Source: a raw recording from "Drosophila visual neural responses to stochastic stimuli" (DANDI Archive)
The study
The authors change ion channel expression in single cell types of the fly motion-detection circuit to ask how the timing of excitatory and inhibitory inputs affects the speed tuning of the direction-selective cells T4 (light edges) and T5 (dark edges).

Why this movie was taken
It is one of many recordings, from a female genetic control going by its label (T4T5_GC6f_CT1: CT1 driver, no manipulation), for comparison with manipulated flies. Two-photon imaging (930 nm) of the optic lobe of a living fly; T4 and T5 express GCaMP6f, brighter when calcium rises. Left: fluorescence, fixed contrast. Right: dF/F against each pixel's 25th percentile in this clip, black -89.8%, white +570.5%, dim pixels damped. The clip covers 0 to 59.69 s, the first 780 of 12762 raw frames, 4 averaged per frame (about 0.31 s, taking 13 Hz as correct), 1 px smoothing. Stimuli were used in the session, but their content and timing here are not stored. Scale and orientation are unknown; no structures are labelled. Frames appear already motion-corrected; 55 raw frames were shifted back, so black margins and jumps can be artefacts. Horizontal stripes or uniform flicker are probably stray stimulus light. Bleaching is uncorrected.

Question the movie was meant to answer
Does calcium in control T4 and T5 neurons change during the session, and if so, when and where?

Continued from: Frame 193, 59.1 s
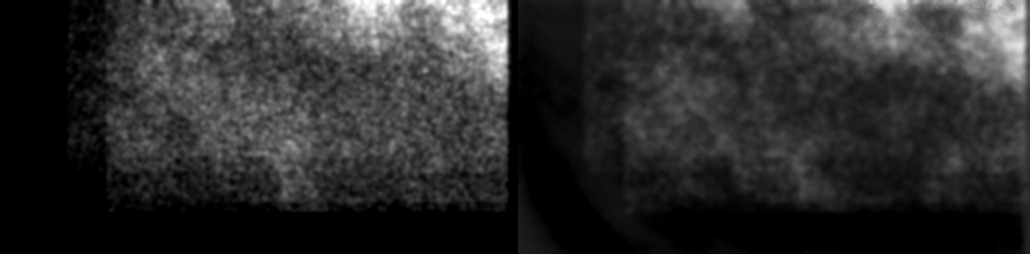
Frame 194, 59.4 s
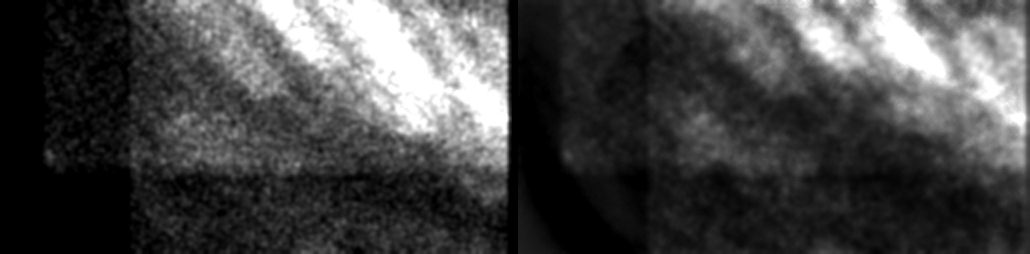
Densely labelled T4 and T5 processes from beyond the opposite margin have probably been carried into view by a large tissue movement, rather than activated where they now appear. By 59.4 s broad, roughly parallel bands cover neuropil that was near rest at 59.1 s. The edge strip and central spot are not recognisable, and internal seams show that differently shifted frames were averaged. Such processes landing on low-baseline pixels would give several-fold dF/F without any calcium entry, which supports my reading of the opposite margin at 59.1 s.

The bands could be lobula plate layers or axon bundles, although averaging displaced copies could make one structure look like several. Strong calcium entry during the movement is not excluded: the resting brightness of this tissue is unknown, and one other control fly responds at this point in the session.

The more secure responses remain the brief, local ones seen while the anatomy held still, such as at 23.4 and 46.8 s.

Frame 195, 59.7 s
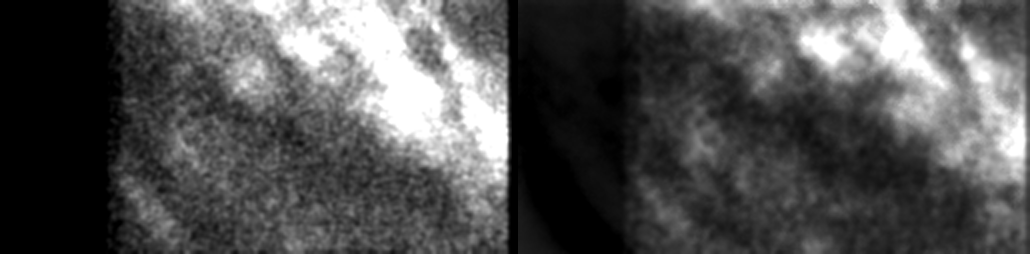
The densely labelled T4 and T5 processes stay in view to the end of the clip, more likely because displaced tissue remains in the plane than because of prolonged calcium entry. By 59.7 s the internal seams are gone, so the averaged frames were probably shifted alike, yet two broad bands still stand apart with a clear dark gap between them. That makes separate layers or axon bundles likelier than copies of one structure.

The bands change outline, one now broad with a clumped group beside it, and tissue beyond the other darkens. Continued movement explains this best. High dF/F persists, but these pixels' baseline belongs to other tissue, so strong activity is neither shown nor excluded. A weak strand near the missing-data margin could be the displaced edge strip, but its identity is uncertain.

The clip ends here with anatomy still unrecovered, so return to rest cannot be checked.

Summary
T4 and T5 compare excitatory and inhibitory inputs that arrive at different times, and preferred motion depolarises them enough to admit calcium. CT1 probably supplies some of this inhibition; here it was unmanipulated. GCaMP6f showed a mostly resting population broken by brief, local responses. Three groups brightened from 7.4 to 7.7 s, and one central spot lasted until about 11.1 s. An elongated group beside the edge strip responded at 11.4 s and a central group at 12.6 s. Activity travelled along the arc beside the strip from 23.1 to 24.3 s, and a central pair flickered at 26.2 s. Local groups led up to a continuous band loaded with calcium at 33.8 s, whose later course was obscured by movement. The cells were quiet from 36.6 s until 46.2 s, apart from one doubtful spot at 42.5 s, and a streak responded at 46.8 s. Separate groups followed at 52.3 and 53.2 s, and probably at 56.3–58.5 s. Meanwhile stray light rose and fell across the whole field, high from about 12.5 to 20 s and 39 to 44 s, lifting dF/F without calcium. Jumps at 24.6–24.9, 40.9–41.2, 43.7, 48.6, 50.8 and 59.1 s hid tissue; the bright bands at 59.4–59.7 s are probably displaced processes.

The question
Partly. Calcium does change in control T4 and T5, in small groups, usually for about a second. The clearest moments are 7.7, 12.6, 23.1–24.3 and 46.8 s, because brightening was local while the anatomy held still. The band at 33.8 s is also strong, though its later outline is less certain. Responses at 11.7, 53.2 and 56.3–58.8 s are mixed with movement or focus changes. Those at 24.9, 43.7, 48.6 and 59.1–59.7 s cannot be read as activity or inhibition. Stray light gives an indirect stimulus record: several strong responses fell while it was changing, at times when other control flies also responded. The movie still does not show what was displayed, T4 or T5 identity, or direction or speed tuning, and cannot compare this control with manipulated flies.

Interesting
1. Stray light rose near 8–13, 34–39 and after 57 s and fell near 21–25 and 45–49 s, at much the same times in four other control flies. Their calcium activity clustered around 12–13, 23–25, 33–35 and 45–47 s. This fly responded in all four windows and was quiet on the bright plateaus, as expected if moving edges changed the screen. High confidence in the shared light cycle. Low to moderate confidence that it explains this fly's responses, because the match in activity over the whole clip was weak and responses at 7.7, 28–33 and 52–57 s fall outside the windows. Test with stimulus logs and repeats in the full recording.

2. Activity moved along the same arc beside the strip, in the same direction, at 11.4–12.3 and 23.1–24.3 s, once as the light rose and once as it fell. T4 and T5 cells sharing a retinotopic map could each be driven by an edge crossing their columns. Moderate confidence in the sequence, low in its cause. Test by mapping receptive fields along the arc with light and dark edges in both directions, with T4 and T5 labelled separately.

3. The central spot stayed bright from about 8.3 to 11.1 s, longer than most responses, and strengthened again at 10.2 s. It could mean repeated or sustained drive, or slow calcium clearance in those processes. Low to moderate confidence. Test with repeated brief stimuli, plus voltage imaging and a calcium-insensitive red marker.

